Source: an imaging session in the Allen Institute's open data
# In layer 5 of a running mouse, weak and strong patterns favour different cells

Layer 5 carries the output of visual cortex to the rest of the brain, and a simple expectation is that a stronger image produces more output. In this mouse, averaged over a two-second grating, that held only up to 20% contrast. A further fourfold rise strengthened about as many neurons as it weakened, so the total stayed level while the identity of the active cells changed. About a third of the driven neurons responded best at 20% contrast or less, and some ignored a strong grating entirely.

This was unexpected. An earlier survey of the same mouse line, at similar depth and with the same kind of grating but different rules for classifying cells, found that layer 5 neurons almost exclusively prefer high contrast (Millman et al., 2020, eLife). One feature of the present animal may matter: it hardly ever stopped running. What follows is largely a portrait of layer 5 during sustained locomotion, with one six-minute rest for comparison.

## The cells and the experiment

Layer 5 pyramidal neurons each send a thick apical dendrite, the trunk, up towards the cortical surface. Some project to other cortical areas and the striatum, others to the thalamus, superior colliculus and brainstem. The Rbp4 line used here labels both kinds, and this recording cannot tell them apart.

The mouse was an 88-day-old female whose Rbp4 neurons made the calcium indicator GCaMP6f. Eight planes, 250 to 421 µm deep in one 400 µm wide patch of primary visual cortex, were imaged 9.5 times a second for 63 minutes. The upper three planes cut mostly through trunks, judging by their position and activity, the next four held the cell bodies, and the deepest gave no usable cells. Many neurons appeared in several planes. Counted once each, there were 111 active cell bodies, at depths of 323 to 396 µm. An "event" below is a calcium transient well above the noise, probably a burst of spikes, and a cell is "active" on a trial if it produced one.

The head-fixed mouse had no task. It watched gratings drift in eight directions, for two seconds each, with one second of grey between them. Direction names such as "upward" assume the institute's usual convention for angles. One block varied contrast from 5 to 80% at a drift rate of 1 Hz. Another varied the rate from 1 to 15 Hz at 80% contrast. After six minutes of grey screen, both blocks were repeated, for 1,091 gratings in all. Neural responses began and ended with the gratings, as timed by a light sensor on the screen. The mouse ran for 87% of the session, at a median of 33 cm/s.

## Contrast decides which cells respond

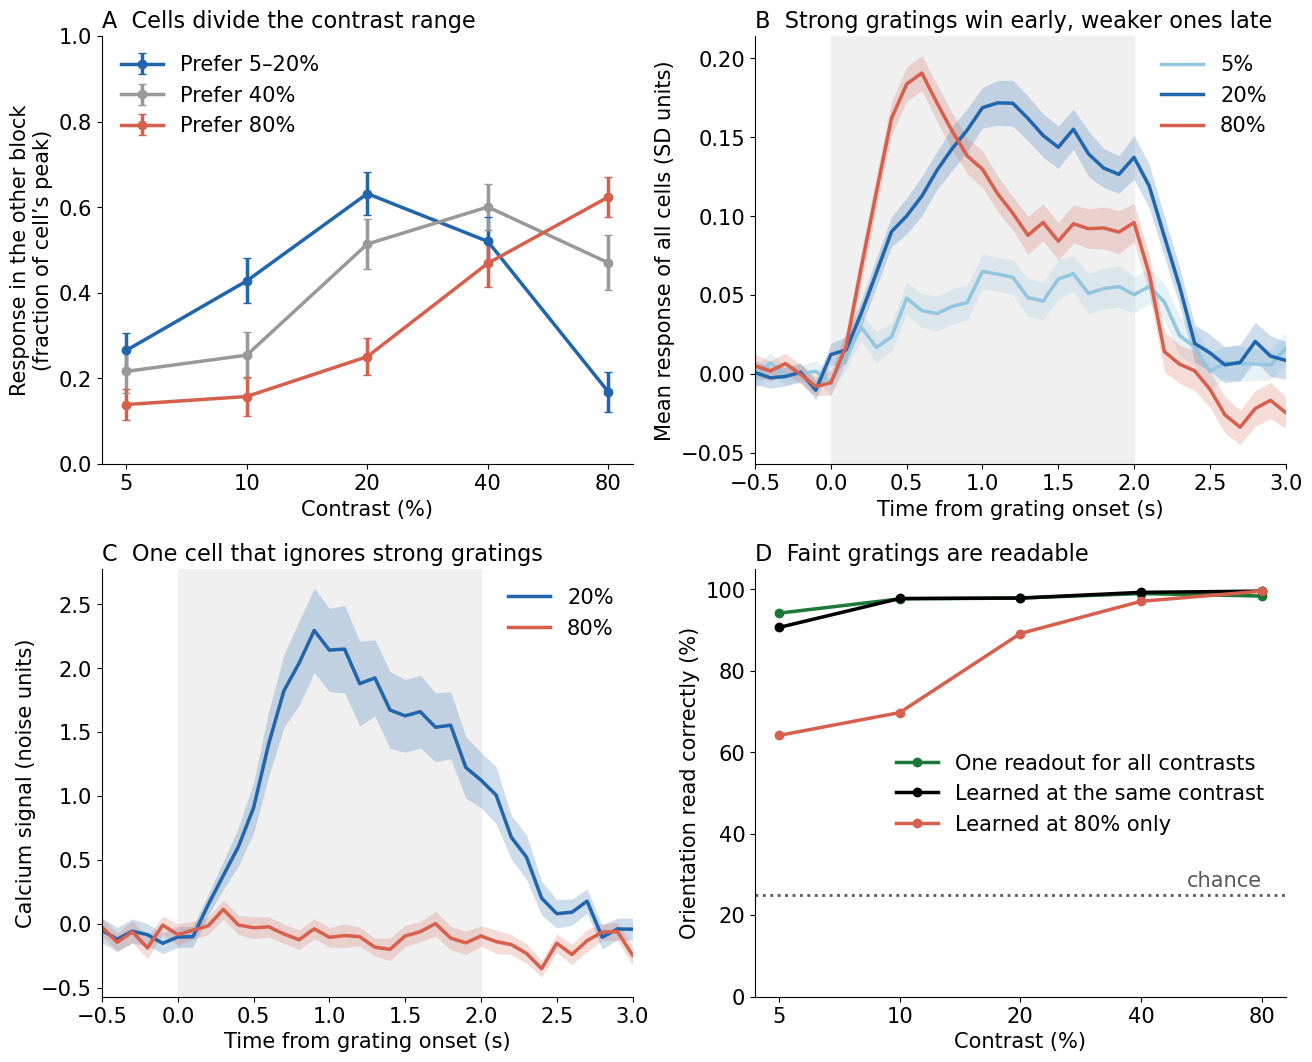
**A third of the driven cells prefer weak gratings.** Gratings of 20, 40 and 80% contrast activated 6.9, 7.2 and 7.3% of the cells per trial, and the mean response was equally flat. Individual cells were far from flat. Of 84 neurons driven in the contrast blocks, 29 peaked at 20% or below, 21 at 40% and 34 at 80%. Most of the first group peaked at 20% itself, and only about a dozen at 5 or 10%. Cells that preferred 20% or less in one block did so again in the other, 34 minutes away, where an 80% grating drew only about 30% of the response to their favourite contrast (panel A). Panel C shows an extreme case.

Across all 111 cells, 30 were significantly more active at 10–20% than at 80%, and 38 showed the reverse. The two kinds were intermingled. The exact count depends on the measure. It fell from 30 to 20 on trials with steady running speed, to 18 with no correction for the glow of surrounding tissue, and to 17 when only large events were counted. A cautious estimate is therefore 15 to 27% of all active cells.

The preference for weak gratings developed during the stimulus (panel B). The first half second of the response grew with contrast all the way to 80%. At that contrast the population's calcium signal then peaked and fell by about half. Strong gratings also slowed the mouse, but the fall was as large when it kept its pace. At 20% the signal rose slowly, overtook the 80% response at about 0.9 s and stayed ahead (p = 0.002). Only 13 cells favoured low contrast in the first 0.8 s, whereas 33 did late in the grating.

This time course suggests that strong gratings recruit delayed inhibition. Millman and colleagues found a circuit that could supply it. Somatostatin interneurons, which inhibit pyramidal cells, prefer high contrast. VIP interneurons, which inhibit the somatostatin cells, prefer faint gratings moving from front to back and respond much more during running. In that study the boost to weak stimuli appeared in the upper layers. My guess is that sustained running extends it to layer 5. In keeping with this, front-to-back drift at 5–10% contrast activated 6.2% of the cells and the opposite direction 3.5%, a bias absent at 80%. But no interneurons were recorded here, adaptation of the excitatory input could give a similar time course, and the mouse never rested for long during a contrast block, so the role of running is untested.

**Even a 5% grating is legible in the output.** The faintest gratings raised the active fraction only from 2.5% on blank trials to 3.7%, which is one or two extra cells. Yet 28 neurons already distinguished between the gratings' directions at this contrast. From a single trial, the population identified which of four orientations had been shown about 90% of the time, against 25% by chance. The mouse's running speed alone gave 26%.

The pattern for faint gratings was only partly a weaker copy of the pattern for strong ones. A readout learned at 80% contrast was almost perfect on new 80% trials but only 64% correct at 5% (panel D). The probable reason is that each cell combines sharp orientation tuning with its own limited window of contrast. The two patterns did not conflict, however. One fixed readout, learned from all contrasts together, was 94% correct at 5% and 98% correct at 80%. A target that pooled cells with different contrast preferences could therefore read orientation without knowing the contrast.

## Very fast motion and the running state

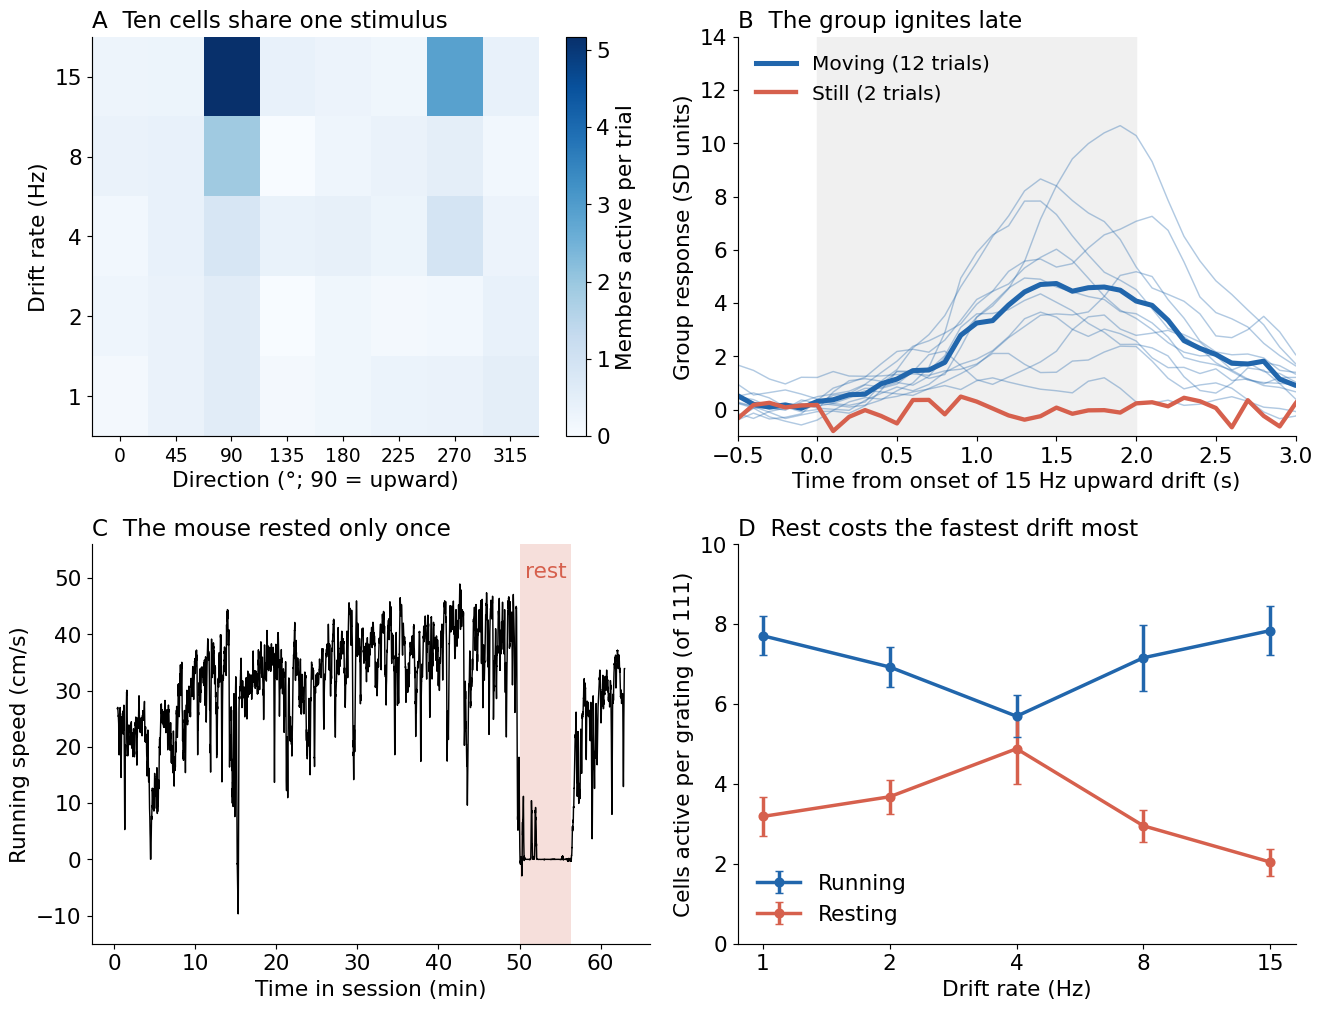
**A scattered group of cells responds to fast vertical drift.** Preferences for drift rate piled up at both ends of the tested range. Of 82 neurons driven in those blocks, 35 preferred 1 Hz and 22 preferred 15 Hz, while 25 shared the three rates in between. At 15 Hz the stripes sweep past at 375 degrees per second. The fast cells were not a class apart, since 16 of the 22 were also driven by the slow gratings of the contrast blocks, some preferring weak contrast and some strong.

Ten of the 22 fast cells had the same best stimulus, 15 Hz upward drift (panel A). While the mouse was moving, a member was active on 52% of these presentations and on 29% of the downward ones, compared with 4% of other gratings overall. The members lay a median of 167 µm apart, much like any other cells. The same stimulus was also the most effective of all 72 in each of the three planes of trunks, which largely sample the same neurons.

Ten cells sharing a favourite could be a coincidence (p = 0.10), but their joint response repeated. Eleven cells preferred this stimulus in the first drift-rate block. In the second block, its three presentations during movement produced that group's first, second and fifth largest responses out of 155 trials.

The group was slow to respond to its fast stimulus (panel B). Members reached half their peak after a median of 0.9 s, compared with 0.4 s for cells preferring 1 Hz. Cells preferring 4 or 8 Hz were also slow, so the delay is not unique to the group. A slow build-up would fit recurrent excitation among similarly tuned cells, or a gradual escape from inhibition. Shared input from elsewhere would explain the joint activity equally well.

**Rest halves the output and leaves little response to the fastest motion.** Fifty minutes in, the mouse stopped for about six minutes (panel C). A grating then activated 3.3 cells on average, compared with 7.1 during running in the same block. Responses to preferred gratings weakened in 65 of 82 cells, falling on average to about a third. Activity recovered when running resumed, which argues against bleaching or slow drift of the focus. The deepest cell bodies dimmed at rest, but those in the other planes kept their brightness and still lost half their activity.

The loss was uneven (panel D). At 15 Hz the number of active cells fell from 7.8 to 2.0, at 1 Hz from 7.7 to 3.2, and at 4 Hz only from 5.7 to 4.9. The two fastest rates lost more than the other three (p = 0.001, for a split chosen after the fact), but 15 Hz did not lose significantly more cells than 1 Hz. The fast vertical group produced no events on the two occasions when its stimulus found the mouse still. Orientation remained readable at rest, on 81% of trials rather than 100%.

Running acted more like a switch than a dial. From a walk to more than 35 cm/s, the active fraction stayed between 5.8 and 6.9%. Nor was running sufficient. During the long grey screen the mouse ran at 37 cm/s, yet 44 cells produced no event at all, compared with 14 and 5 cells in the six minutes of gratings before and after. Four minutes of gratings in complete stillness left only 22 cells silent, against more than 50 in an equal stretch of running before the grey screen. Visual input seems to recruit most of these neurons, and the active state to amplify their responses.

Locomotion is known to turn transient responses in visual cortex into sustained ones (Horrocks et al., 2024, Nature Communications). Cells that need a second to build up might depend especially on that change, although the slow response to 4 Hz largely survived. There was only one rest and no pupil measurement, so stillness cannot be separated from drowsiness or partly closed eyes.

## One neuron at several depths

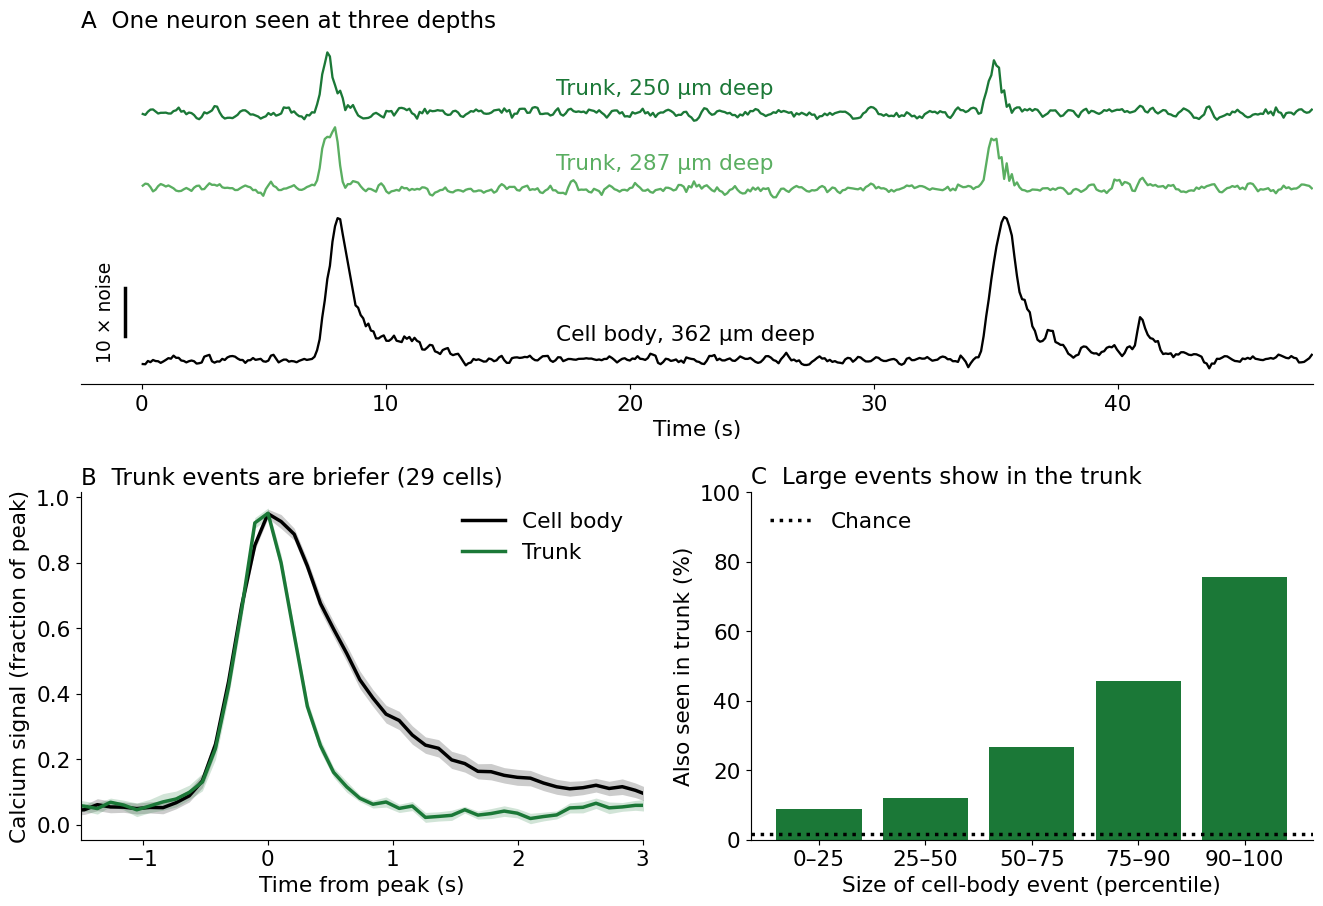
**Trunks repeat the cell body's large events, more briefly.** Most of the active profiles in the upper planes belonged to neurons below them. For 63 of 77, the best-matching cell body lay within 30 µm of a line running down through the tissue at a common tilt of about 15 degrees. Chance would give 3%. Twenty-nine neurons could be paired confidently with a trunk 57 to 146 µm above the cell body (panel A).

Events large enough to show in both places lasted 0.56 s at half height in the trunk, compared with 0.95 s in the cell body (panel B), and the trunk signal was the faster one in 27 of the 29 neurons. Out-of-focus light from the cell body would have shared its time course. The likely cause is geometric: a thin process has more membrane for its volume and clears calcium faster.

Coupling looked lopsided. Of trunk events, 79% came with an event in the cell body, but only 26% of cell-body events were visible in the trunk. That share rose from 9% for the smallest quarter of events to 76% for the largest tenth (panel C). Francioni et al. (2019, eLife) described a similar asymmetry and proposed that slow spike trains fade as they travel up the dendrite, whereas fast bursts invade it.

The present data give only modest support to such a threshold. Small events still left a trace in the trunk on average, and relative to their size, large events were transmitted only 1.3 times better. Many apparent failures are probably signals lost in the noise of a dim dendrite. There was also no sign that these trunks, paired by their shared activity, had preferences of their own. Across the two halves of the session, a trunk's tuning matched its cell body's almost as well as it matched itself (correlations of 0.27 and 0.30, against 0.02 for another cell).

## Sparse, stable and nearly independent

**Cells respond rarely but keep their preferences.** The median neuron produced 1.1 events a minute, typically lasting a second or less, and the busiest fifth of the cells produced 47% of all events. A typical grating activated 6 of the 111 cells, and none activated more than about 20.

Nevertheless, 100 cells depended significantly on the stimulus, which explained a median of 20% of their variation from trial to trial. The median cell exceeded half its peak response for just 4 of the 72 gratings. Stripes at right angles to the preferred ones drew 3% of the best response, while the opposite direction of drift drew a little over half. Even its best grating gave the median cell a clear event on only one trial in four, although a quarter of the cells managed more than 60%.

In driven cells, tuning across all the gratings of a block correlated at about 0.6 with tuning in the repeat block. The best orientation was the same for 65% of cells in the contrast blocks and 74% in the drift-rate blocks, against 25% by chance. Interleaved trials of the contrast blocks agreed somewhat better than separate blocks did (0.72 against 0.60). Most of the disagreement is therefore trial-to-trial noise, with a small real change over half an hour.

During running, cells fluctuated almost independently. With the stimulus accounted for, the average pair correlated at 0.02, and distance made little difference. The strongest shared fluctuation held 3.4% of the variance, compared with 1.7% in shuffled trials. Pairs with similar tuning correlated at 0.053 and dissimilar pairs at 0.014, as expected if like-tuned cells share inputs or connections. A steady aroused state may remove the slow swings that otherwise bind cortical cells together. Imaging noise also lowers these values, and a milder correction for surrounding glow raises the average to about 0.05. Near independence helps explain how unreliable cells add up to a reliable message.

## The mouse reacts to the gratings

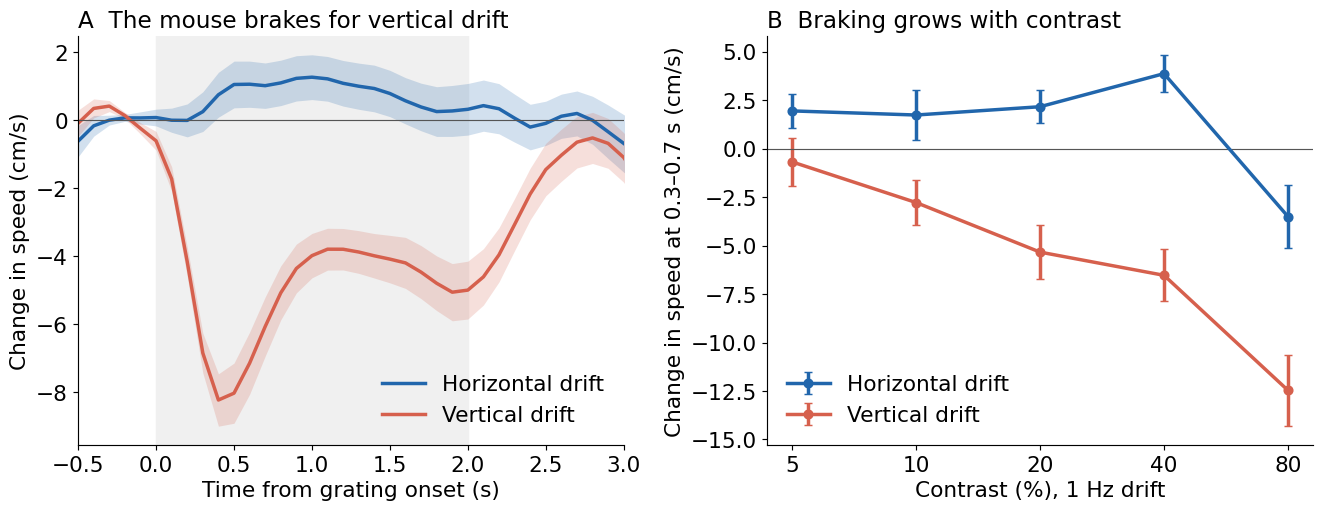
**Vertical drift makes the mouse brake.** Although nothing was asked of it, the mouse slowed by 7.3 cm/s, from about 32 cm/s, when a strong grating began drifting up or down. Horizontal drift changed its speed by only +0.8 cm/s on average. Braking was deepest after 0.4 s, and the difference appeared in all four blocks. One diagonal axis also caused clear slowing. For slow vertical drift, braking grew from 0.7 cm/s at 5% contrast to 12.5 cm/s at 80%.

Layer 5 projects to midbrain centres that can interrupt movement, but these cells gave little sign of issuing the command. Their activity in the first half second did grow with contrast as braking did, more than doubling between 20 and 80%. Yet it was just as large for horizontal drift, which caused little or no slowing. For a given grating, hardly any cell tracked how hard the mouse braked, and the population did so only weakly (a correlation of about 0.1). The fast vertical group responded after the braking had peaked, and its members were active on just 6% of hard-braking trials with other gratings. My guess is that the braking is a subcortical reflex to image motion that conflicts with forward running, although a cortical contribution is not excluded.

## What this session adds

These are 111 active neurons from one patch of cortex in one mouse, and cells that never produced clear events are not counted. Within those limits, the session shows that a preference for weak contrast can be common and repeatable in layer 5, and that a flat population response can hide a large exchange of active cells. Its single rest also suggests that recordings from a still mouse may understate this layer's sensitivity to very fast motion. The deciding experiment would present the contrast series to the same cells during both running and rest. If the proposed inhibitory mechanism is right, the cells that prefer faint gratings should be among the first to fall silent when the mouse stops.

